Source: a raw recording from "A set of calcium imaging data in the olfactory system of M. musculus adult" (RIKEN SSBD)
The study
In vivo two-photon GCaMP imaging of the adult mouse olfactory system (sensory neuron cell bodies, their axon terminals in glomeruli, and mitral/tufted cells), comparing activity during nasal airflow and during odors at several dilutions.

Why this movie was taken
It is one recording of many in that collection, not chosen for what it shows, and may be uneventful. A living, tracheotomized mouse expresses GCaMP3 (brighter when calcium rises) in mitral/tufted cells; that these are dendrites in glomeruli is inferred. Odor: cineol, 1:100 (from the file name). Artificial sniffing, one cycle per 0.6 s (inferred). Both panels show the same 509 x 509 µm field. Left: fluorescence, gray. Right: dF/F against the 48-53 s mean; black no change, red +30%, yellow +80%, white +150% or more, blue -25%, cyan -50%. 88 frames, 0.429 s apart, cover 39.9-77.3 s of an 81 s recording. Stimulus times are not recorded; onset near 55 s is inferred from sampled trials of this series, and the end is unknown. Limits: 3-frame running mean, blur, no motion or bleaching correction, detector offset not subtracted; sniffs are not resolved, and flicker or banding may be aliasing.

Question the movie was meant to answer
Does mitral/tufted-cell calcium signal change around cineol delivery, and if so where, when and in which direction?

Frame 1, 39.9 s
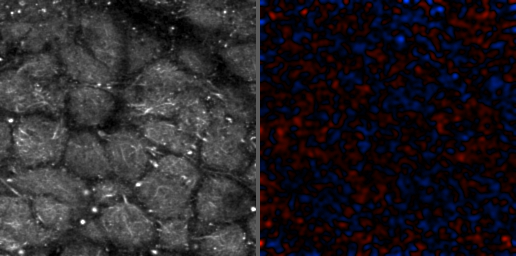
The mitral and tufted cells, the output neurons of the olfactory bulb, are seen here where they probably send their apical dendrites into glomeruli. Each rounded territory, roughly 70-110 µm across, is filled with a haze of fine dendritic tufts and some brighter, thicker branches. The dark seams between territories are probably juxtaglomerular cells and neuropil without GCaMP3, and the broader dark band near one corner may be a blood vessel.

In the mouse bulb, sensory axons expressing one odorant receptor type converge on a glomerulus and release glutamate onto these tufts. Depolarization and spikes that spread back into the dendrites admit calcium, which brightens GCaMP3, while local interneurons can hold the same cells down. Cineol should therefore test which glomeruli are excited, which are suppressed, and which ignore it, against the drive that airflow alone can provide through mechanosensitive sensory neurons.

For now the cells appear to be at their pre-odor baseline, some 15 s before the inferred onset. Small rises and falls are intermixed at a scale finer than a glomerulus, and no whole tuft stands out from its neighbours. Resting brightness mostly reflects expression and dendrite density, so brighter glomeruli are not necessarily more active.

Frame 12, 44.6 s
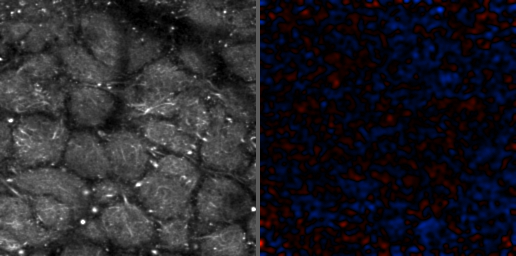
The mitral and tufted cells remain at their pre-odor baseline, about 10 s before the inferred onset, and no glomerulus shows a lasting response. The dendritic tufts and their bright branches look unchanged, so the network of glomeruli is stable enough to compare over time.

Activity does fluctuate weakly, sometimes at the scale of a whole glomerulus. The tufts in one small glomerulus near the lower edge rose by about 9% around 42.5 s and are now about 6% below baseline, while a larger neighbour dipped by about 4% near 43.8 s. Sister mitral and tufted cells share sensory input and are electrically coupled within a glomerulus, so spontaneous or airflow-driven input could move their calcium together (PMC13116878 reports airflow-dependent basal activity specific to single glomeruli). That is only a possibility here. Undersampling of a regular 0.6 s sniff should give waves of about 1.5 s, faster than this rise and fall, though irregular sniffs could still contribute. A dip this size before odor also means that a comparable decrease later would be weak evidence for inhibition by cineol.

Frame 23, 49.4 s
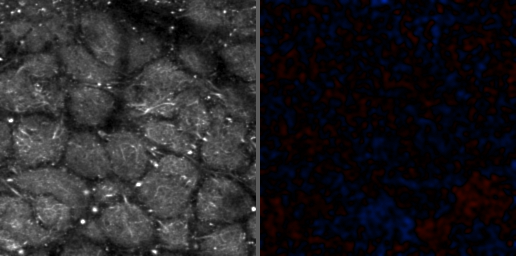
The mitral and tufted cells are still in their pre-odor state, but the tufts of a few glomeruli near the lower edge keep drifting up and down, each on its own schedule. The small glomerulus noted earlier recovered from its dip to about 7% above baseline by 46.3 s, faded, and is weakly raised again. A larger one beside it, toward the corner, stayed slightly low from about 46.8 to 48.5 s and is now slightly high, while the glomerulus on the small one's other side is slightly low.

Opposite signs in neighbours argue against bleaching or a uniform brightness change. They fit weak spontaneous or airflow-driven input shared within a glomerulus but differing between glomeruli. The small glomerulus peaks almost 4 s apart, slower than the 1.5 s beat expected from undersampling a regular 0.6 s sniff. Local tissue movement is not excluded.

The overall flicker looks calmer partly because this moment lies inside the dF/F reference window. An odor response must therefore outlast or exceed these swings.

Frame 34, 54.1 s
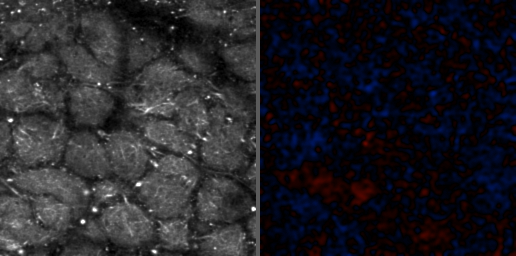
The mitral and tufted cells still show only brief fluctuations particular to single glomeruli, with no sustained response. The small glomerulus near the lower edge fell about 6-8% below baseline at 50.2-51.1 s, rose above it at 52.4 s and was nearly neutral by 53.2 s. The larger glomerulus on the side away from the corner was low at 49.4 s, high at 51.1 s, then faded. Such reversals confined to one glomerulus strengthen the idea of shared input to sister cells, and they are slower than the beat a regular undersampled sniff would give.

By 54.1 s, tufts in an elongated glomerulus farther along and in a second small one at its end have brightened together, by only about 3% and 6%, having been near baseline at 53.2 s. This could be the first excitation by cineol, since the onset time is only inferred and the running mean can pull a rise slightly earlier. However, the elongated glomerulus also rose weakly at 51.1 s, so persistence must decide. The weak, scattered decreases elsewhere are too small to call inhibition.

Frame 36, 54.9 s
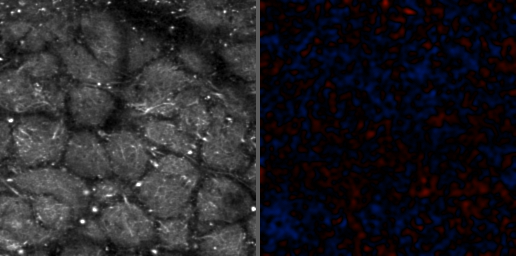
The mitral and tufted cells have not entered a sustained response. The joint rise in the elongated glomerulus and its small neighbour was still present at 54.5 s but had largely faded by 54.9 s, leaving scattered traces. This weakens the suggestion that it was the first excitation by cineol. It looks more like the earlier swings: a brief, weak input shared by sister tufts, perhaps spontaneous or airflow-driven. Because of the three-frame averaging, the burst could have been as short as one original frame, and an undersampled sniff remains possible.

The tufts in the glomeruli toward the nearby corner have stayed slightly below baseline since 54.1 s, a little more clearly now. Local interneurons could be restraining them, but the same area dipped before odor, so inhibition by cineol is not shown. Faint increases on the opposite side of the field are patchy and do not fill a glomerulus. If odor is arriving near 55 s, its effect on these cells is not yet distinguishable.

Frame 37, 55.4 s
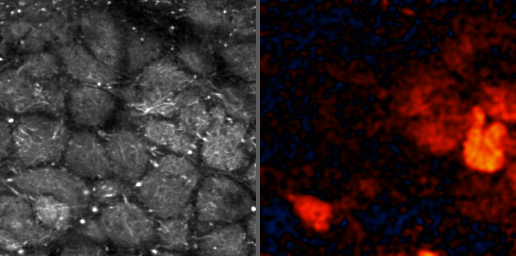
The mitral and tufted cells of selected glomeruli have abruptly become excited, almost certainly the first response to cineol. Within one frame step, tufts throughout a glomerulus near one side of the field rose by roughly 45-50%, far beyond the earlier swings, and they now also stand out in raw fluorescence. Its immediate neighbour rose by about 20%. A small glomerulus just below the elongated one, not the one that fluctuated before, rose by about 25%, as did another cut off by the lower edge. Two larger glomeruli beside the strongest one rose more weakly and diffusely, by about 10-20%.

The strong signals stop at glomerular borders, and several neighbours stay near baseline. This fits receptor-specific sensory axons releasing glutamate onto the shared tufts, with the graded strength probably reflecting receptor affinity for cineol and local inhibition. Out-of-focus fluorescence may contribute to the diffuse rises. The running mean blunts the onset, so the true rise may be steeper and slightly later.

The elongated glomerulus has not joined, so its earlier burst was probably not odor-driven. The corner glomeruli remain only slightly low, so inhibition is still unproven.

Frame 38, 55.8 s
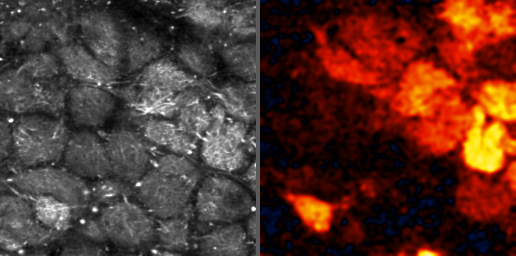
The mitral and tufted cells are now responding to cineol in many more glomeruli, and those already active have strengthened. Tufts in the leading glomerulus have reached roughly +85%, and its immediate neighbour about +65%. The large glomerulus with thick bright branches has risen to about +45%, with a sharp border and visible brightening in raw fluorescence, so out-of-focus light no longer explains its earlier diffuse rise well.

Tufts near the far corner, beyond the dark band, were almost silent one frame step ago and are now near +50%, level with the small early responder, while a group nearer the middle of that edge has risen more weakly, by about 20-30%. This order need not mean that the far corner's receptors respond later. The frame is read line by line, and the far corner is probably read about 0.2 s before the leader, enough to explain its apparent lag.

Several central and lower glomeruli remain near baseline, so recruitment is broad but selective. The slight dips at the opposite corner have mostly faded, further weakening the case for inhibition.

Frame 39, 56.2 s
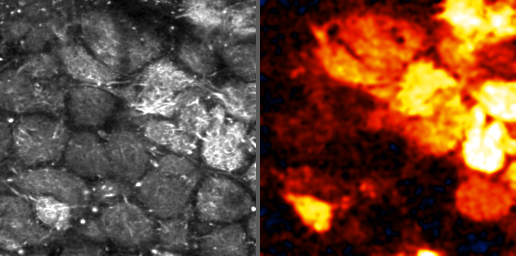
The mitral and tufted cells are still being driven harder by cineol, with calcium climbing in nearly every responding glomerulus. Tufts in the leading glomerulus and its neighbour now approach or exceed +150% in places, those in the far corner are above +100%, and the glomerulus with thick branches has passed +80%. Continued glutamate release and repeated spiking probably add calcium faster than the dendrites clear it, although GCaMP3 kinetics and the running mean also stretch the climb.

Glomeruli differ in time course. The small early responder gained less than the others, reaching about +75%, and may be nearing its plateau. A round one beside the leading glomerulus has gone from a faint rise to about +40%, filling its outline sharply, which suggests slower recruitment rather than stray light. The elongated glomerulus has now joined weakly, at about +15%, and a branch-rich glomerulus far from the leader has begun to rise, to about +8%.

Several central and lower glomeruli remain near baseline despite strongly active neighbours, so excitation is still selective. No glomerulus shows a clear decrease.

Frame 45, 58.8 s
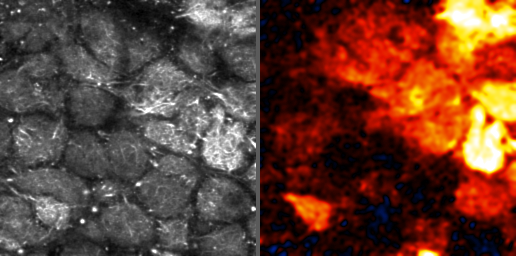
Calcium in the mitral and tufted cells peaked near 56.7 s and is now falling in most responding glomeruli, at different rates. Tufts in the thick-branched glomerulus dropped from about +105% to +50%, the large ones beyond it from about +55-75% to +25-30%, and the small early responder to about +45%. The leading glomerulus, whose raw fluorescence implies a peak near +170% beyond the display ceiling, has slipped to about +135%. The far corner has lost a similarly small share.

A shared fading of odor, or calcium clearance alone, would not easily give losses of half in some glomeruli and a fifth in others. Receptor adaptation and feedback inhibition by periglomerular cells, which can reduce glutamate release, probably weaken some inputs sooner. In other work, adaptation of glomerular output largely followed the sensory neurons (PMC4585128), and glutamate dynamics differed between glomeruli for one odor (PMC8059884).

The branch-rich glomerulus far from the leader has settled at about +12% without declining. The small glomerulus that fluctuated before odor has risen to about +15%, more than its earlier swings, possibly recruited late. The central lower tufts stay near baseline, so inhibition is unproven.

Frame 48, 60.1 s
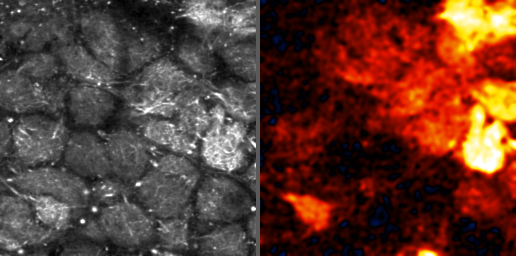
The mitral and tufted cells are settling into a slow, uneven decline, with the strongest glomeruli still being driven. Tufts in the thick-branched glomerulus have slipped to roughly +35%, and the round glomerulus beside the leader, recruited more slowly, has faded from about +30% to +18%. Slow onset with early loss fits a weakly driven input that needs near-peak odor, although adaptation or local inhibition could also end it early.

The leading glomerulus is at about +130%, touching the display ceiling only in places, and the far corner has softened from about +120% to +105%. More than 3 s after the peak, calcium clearance and GCaMP3 decay alone would probably have lowered them further, so sensory axons are likely still releasing glutamate. The small early responder has nearly held at about +40% over this step, so persistence does not simply follow response size.

The central lower tufts are back at baseline, further weakening the case for inhibition.

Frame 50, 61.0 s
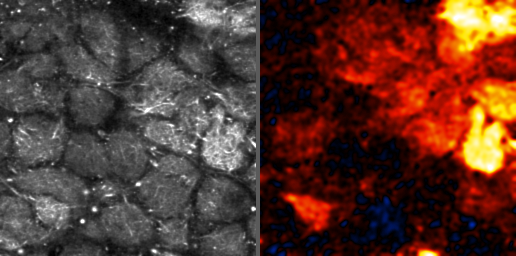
The mitral and tufted cells are still losing calcium slowly, and the decline includes the strongest glomeruli. The leading glomerulus has dropped to roughly +90-125% over most of its area, its neighbour from about +80% to +68%, and the small early responder from about +40% to +30%. A shared fall is what waning sensory input would give, through receptor adaptation or fading odor. All remain far above baseline, so glutamate release has probably not stopped.

In the glomerulus along the lower edge that did not respond to cineol, tufts have sunk to about 3% below baseline, with patches near -7%; the paired central glomeruli are at baseline. Lateral inhibition through interneurons driven by active glomeruli is plausible, but the dip is no larger than the pre-odor swings, and the running mean could spread one low frame over three. It needs to persist.

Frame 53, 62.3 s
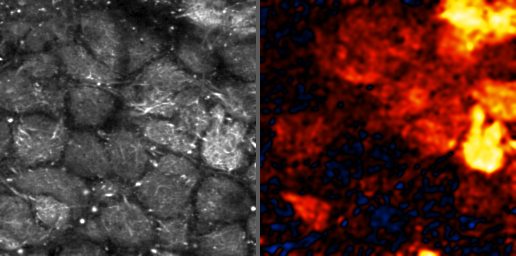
The mitral and tufted cells continue their slow calcium decline, and the two strongest adjoining glomeruli have diverged since the peak. Tufts in the leading glomerulus, after a slight lift to about +115% at 61.4 s, are near +100%, well over half their peak. Its immediate neighbour, which peaked almost as high, has slid to about +55%, a third of its peak. Both were excited early and strongly, so a common drop in odor would not by itself explain the gap. Their sensory axons probably differ in receptor affinity or adaptation, or their local interneurons restrain release differently. The far corner has eased from about +105% to +90%, and the thick-branched glomerulus and those beyond it hold only about +15-30%.

The dip in the glomerulus along the lower edge has not deepened and remains only as a smaller patch, so it failed the persistence test as a whole-glomerulus decrease. The paired central glomeruli are at baseline. Nothing here shows lateral inhibition.

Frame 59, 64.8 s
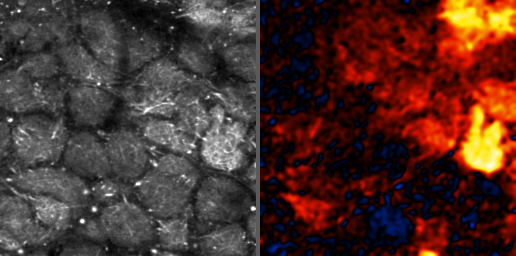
The mitral and tufted cells are separating into a more sustained response and a fading one. Tufts in the leading glomerulus have sagged only from about +115% to +95% since 61.4 s, while its immediate neighbour slid to roughly +45%, the small early responder to about +20%, and the large diffuse glomeruli lost a little more. Calcium clearance alone would not leave so slow a decline, so the leader's sensory axons are probably still releasing glutamate. Its tufts also ripple by about 5% every 1.5 s, which is the beat expected when a 0.6 s sniff is sampled every 0.43 s. The unresponsive central glomeruli lack the ripple, so the sustained drive is probably renewed with each sniff rather than steady.

The tufts along the lower edge that did not respond to cineol recovered by 63.1-63.5 s, then sank again to about 5% below baseline, now across most of the glomerulus. Next to them, a small glomerulus rose to about +15% from 64.4 s, which argues against bleaching. Lateral inhibition could contribute, but this waxing and waning, with neighbours of opposite sign, resembles the pre-odor swings.

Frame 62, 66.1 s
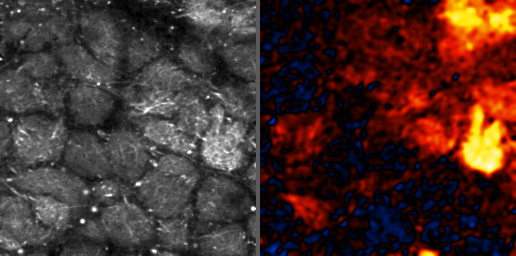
The mitral and tufted cells keep the cineol response in a few glomeruli while the weakly driven ones fall back toward baseline. Tufts in the leading glomerulus are still at about +90-100%, the far corner at about +70% and the glomerulus cut off by the lower edge at about +45%, whereas the thick-branched glomerulus has sunk to about +15%. Some ten seconds after onset, such persistence probably requires continued glutamate release. The large diffuse glomeruli near the far edge have lost a little more.

The small glomerulus near the lower edge that rose at 64.4 s is back near baseline by 65.7 s, so it was a brief fluctuation. Its low neighbour was deepest and most uniform at 65.3 s, at only about -6%, and is now breaking into a fainter patch, again reversing as the pre-odor swings did. Meanwhile, the branch-rich glomerulus far from the leader still holds the +10-12% it reached soon after onset, a weak but non-adapting response. Faint decreases elsewhere are too small to separate from drift, so inhibition remains unproven.

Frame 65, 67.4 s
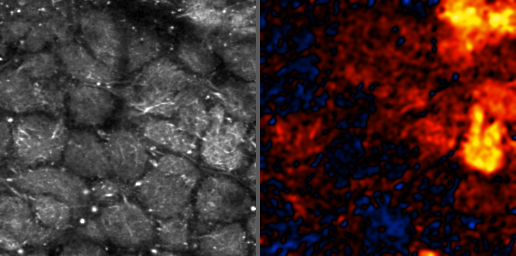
The mitral and tufted cells of an early responder are nearly back at baseline, and the strongest glomerulus is beginning to lose calcium faster. Tufts in the small early responder fell from about +15% to +4% over 1.3 s. That is fast enough to suggest its glutamate drive has nearly stopped, with calcium clearance and GCaMP3 decay setting the fall. Before odor this glomerulus stayed within about 4% of baseline, so a spontaneous downswing is a poor explanation.

The leading glomerulus dropped from about +85% to +67% in the last frame step, and the one cut off by the lower edge to about +30%; the far corner has barely changed, near +70%. Just below the leader, the round glomerulus that had responded and faded rose again slightly, from about +3% to +9%. Stray light is unlikely, since the leader dimmed meanwhile, but a brief fluctuation is possible.

The low glomerulus along the lower edge deepened again to about -7% at 67.0 s and then eased slightly, while the central pair is close to baseline. Weak inhibition, drift and bleaching remain indistinguishable.

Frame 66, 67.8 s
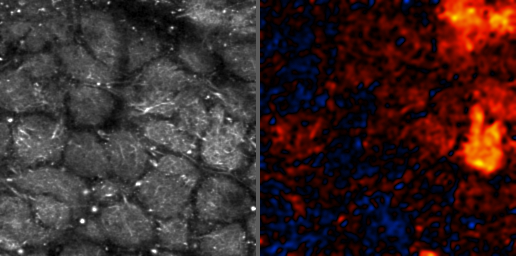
The mitral and tufted cells in all the strong cineol-responding glomeruli are losing calcium together, probably because their shared sensory input is now falling sharply. In one frame step, tufts in the leading glomerulus fell from about +67% to +50%, the far corner from about +68% to +44%, and the glomerulus cut off by the lower edge also dimmed. The leader's neighbour slipped from about +34% to +23%, and the thick-branched glomerulus weakened to about +6%.

Earlier declines were uneven, as separate adaptation or local inhibition would produce. A synchronous drop, including the persistent far corner, better fits odor ending some 12 s after onset, with calcium clearance and GCaMP3 decay setting the pace. The running mean may blunt it, and a missed sniff could mimic it, so the fall must continue.

The unresponsive central and lower-edge tufts stay at or only weakly below baseline, arguing against a uniform brightness loss.

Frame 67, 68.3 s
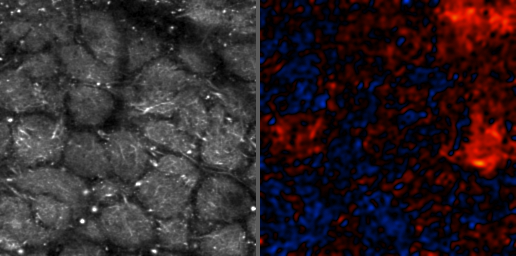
The mitral and tufted cells are rapidly losing their cineol response, which strengthens the case that sensory drive has ended. Calcium in the leading glomerulus has roughly halved again, to just above +20%, and the far corner has fallen alongside it. The glomerulus cut off by the lower edge has dimmed to traces, and the leader's neighbour is near +7%. Another steep drop makes one missed sniff less likely. The pace fits dendrites clearing calcium and GCaMP3 unbinding it after glutamate release falls, although the running mean blurs the rate.

Tufts in the thick-branched glomerulus and the round responder are now at baseline, and the small early responder is about 6% below it. This could be early post-odor inhibition, but the decreases are weak and drift could contribute.

The branch-rich glomerulus far from the leader has slipped only from about +12% to +8%. Its tufts therefore lose calcium more slowly, which argues against a field-wide loss of brightness or focus.

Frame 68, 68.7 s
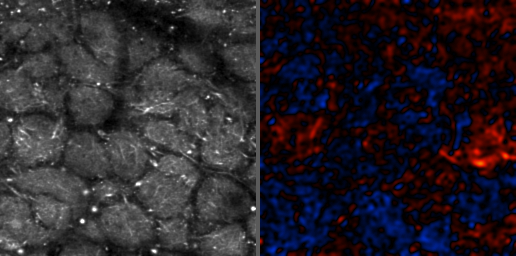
The mitral and tufted cells have lost most of their cineol response, and the continued steep fall makes the end of sensory drive the likeliest cause. Most tufts in the leading glomerulus are now only about 5-20% above baseline, and the far corner has faded to about +7%. So quick a shared fall fits glutamate release stopping while the dendrites clear calcium.

What remains in the leader lies along thin processes at its lower border. One stays near +45% while the tufts around it empty, and another has brightened from about +17% to nearly +30%, so a few dendrites may still be active. Paired thin increases and decreases nearby show a tissue drift of about 1 µm, but it built up earlier and did not jump here. The branch-rich glomerulus is down to about +5%, in branches and tufts alike.

Decreases of about 3-7% now cover the thick-branched glomerulus and the one below it, and the small fluctuating glomerulus near the lower edge. The round glomerulus just below the leader has gone from slightly raised to about -4%. Post-odor inhibition is possible, but drift or bleaching could now be showing through.

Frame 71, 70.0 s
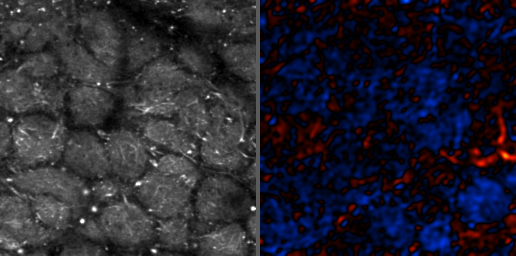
The mitral and tufted cells have essentially finished the cineol response, and some are settling below baseline. Over 1.3 s, the leading glomerulus lost its remaining diffuse tuft signal and the far corner returned to around baseline, as expected if glutamate release has stopped and the dendrites have cleared most of their calcium. The branch-rich glomerulus is down to about +3%, ending its weak response.

Thin processes along the leader's border behave differently. One declined slowly, but two others brightened again, one of them from about +20% to +40% by 69.6 s, while the tufts between them emptied. Slow calcium clearance alone cannot raise a signal, and no sudden lateral tissue movement occurred here, so these few dendrites probably had renewed or prolonged activity after odor; a small local change in depth is the main alternative.

Just below the leader, the round glomerulus that had responded to cineol darkened frame by frame to about 10% below baseline and now fills its outline. This exceeds its pre-odor swings of about 4% and is the best candidate so far for post-odor suppression, perhaps by interneurons or reduced spontaneous input. A neighbour slightly above baseline argues against uniform bleaching, but local focus change remains possible.

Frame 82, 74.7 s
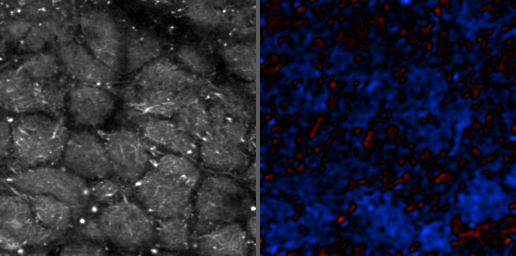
The mitral and tufted cells have returned to a resting state at or slightly below their pre-odor baseline, with no new response. The bright processes along the leader's border dimmed smoothly from 70.0 s, were faint by 71.7 s and had nearly gone by 72.6 s, so their late activity ended within about 3 s. The tissue stayed within a fraction of a micrometre meanwhile, which makes lateral movement an unlikely cause, although a faint trace at 73.4-74.2 s leaves small depth changes possible.

The round glomerulus just below the leader has stayed 7-11% below baseline for almost 5 s, and the unresponsive one along the lower edge has sunk to about -10%. Both exceed their pre-odor swings of about 4%, while a large central glomerulus stays within about 2% of baseline, so uniform bleaching does not explain them. Post-odor suppression by interneurons, or reduced spontaneous input, is plausible; local focus change is not excluded. The small fluctuating glomerulus dips to about -13% and partly recovers, as it did before odor, and the thick-branched glomerulus and the one below it are about 6-8% low. A separate glomerulus at the lower corner, which did not respond to cineol, stays close to baseline.

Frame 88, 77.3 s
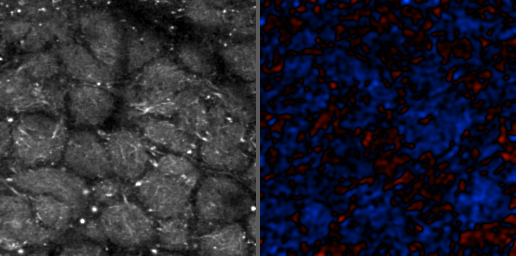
The mitral and tufted cells remain near rest, with some glomeruli partly recovering and no second cineol response. Tufts in the small fluctuating glomerulus near the lower edge were clearly low until about 76.0 s and have recovered from about -13% to -6% by 77.3 s; the unresponsive glomerulus beside it eased from about -11% to -5%. Bleaching alone would not reverse, so fading inhibition, a return of spontaneous or airflow-driven input, or a small focus shift is more likely. The round glomerulus just below the leader is still about 9% low, only slightly shallower than before.

At the lower corner, tufts in a glomerulus that ignored cineol brighten gradually from about 75.6 s, but only by about 3% on average. That is too small to separate from the pre-odor swings. The glomerulus below the thick-branched one stays weakly low.

Overall, cineol produced strong, selective and reversible excitation from about 55.4 s, lasting some 12 s in the leading glomerulus. Decreases after odor were larger than the pre-odor swings in two glomeruli, but their cause was not established.

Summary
Receptor-specific sensory axons excite mitral and tufted cell dendrites in glomeruli, and the resulting calcium entry brightens GCaMP3. From 39.9 to about 55 s, the cells showed only weak, reversing fluctuations, some filling single glomeruli.

At 55.4 s, tufts in a leading glomerulus rose by about 45-50%, with its neighbour, a small early responder and a glomerulus cut off by the lower edge; the far corner joined at 55.8 s. Calcium peaked near 56.7 s, passing the +150% display ceiling in the strongest glomeruli, while several central and lower glomeruli stayed near baseline.

Responses then diverged. The thick-branched, large diffuse and small responders lost most of their signal, whereas the leader and far corner sagged slowly to about half their peak by 67 s, probably because glutamate release continued. From 67.4 to 68.7 s the remaining responses collapsed together, as expected if odor drive ended. By 70.0 s most tufts were near or slightly below baseline. Decreases of up to about 10% remained in some glomeruli toward 77.3 s, with no second strong response.

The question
The movie answers this clearly for excitation and only partly for inhibition. Mitral and tufted cells increased calcium in selected glomeruli, strongest in the leader, its immediate neighbour and the far corner. The 55.4 s frame shows onset, 61.0 s the selective sustained response, 67.8 s the shared fall, and 77.3 s its reversal. Two other cineol trials of the same field show nearly the same glomeruli, onset and fall.

During odor, decreases in an unresponsive lower glomerulus were only about 3-7%, little beyond its pre-odor swings. After odor, that glomerulus and the round one below the leader sank to about -10%, outside their pre-odor range. Similar decreases recur in the other trials, weaker in one, which favors post-odor suppression, but focus, drift and bleaching are uncorrected. Stimulus times are unrecorded, so attribution to cineol is very likely rather than proven.

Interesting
1. Persistence differed strongly between glomeruli and did not follow response size. The leader and its neighbour peaked almost equally, yet near 67 s the leader kept about half its peak and the neighbour about a quarter; a branch-rich glomerulus held a weak +12% with almost no decline. The far corner's apparent late start fits line-by-line scanning and is not a real latency. Receptor affinity, adaptation or local inhibition could set persistence. I am confident of the time courses, not the cause. Test with several dilutions and simultaneous imaging of sensory axon terminals.

2. Thin processes at the leader's border outlasted its tufts, and two brightened again between 68.3 and 69.6 s before fading by 72.6 s. Prolonged activity occurs along the same border in the other trials, with a weaker or no rebound. A few dendrites may fire on after odor. My confidence is moderate that this is neural, since a small depth change could contribute. Test with a calcium-insensitive red label and sparse labelling.

3. During odor, responding tufts rippled every 1.5 s, matching a 0.6 s sniff undersampled by the scan, so the sustained drive is probably renewed at each sniff. The slower pre-odor swings of single glomeruli lack this beat. They may be spontaneous or airflow-driven input shared by sister cells. My confidence is fairly high for the ripple and moderate for the swings. Test with faster imaging, recorded airflow and nostril block.

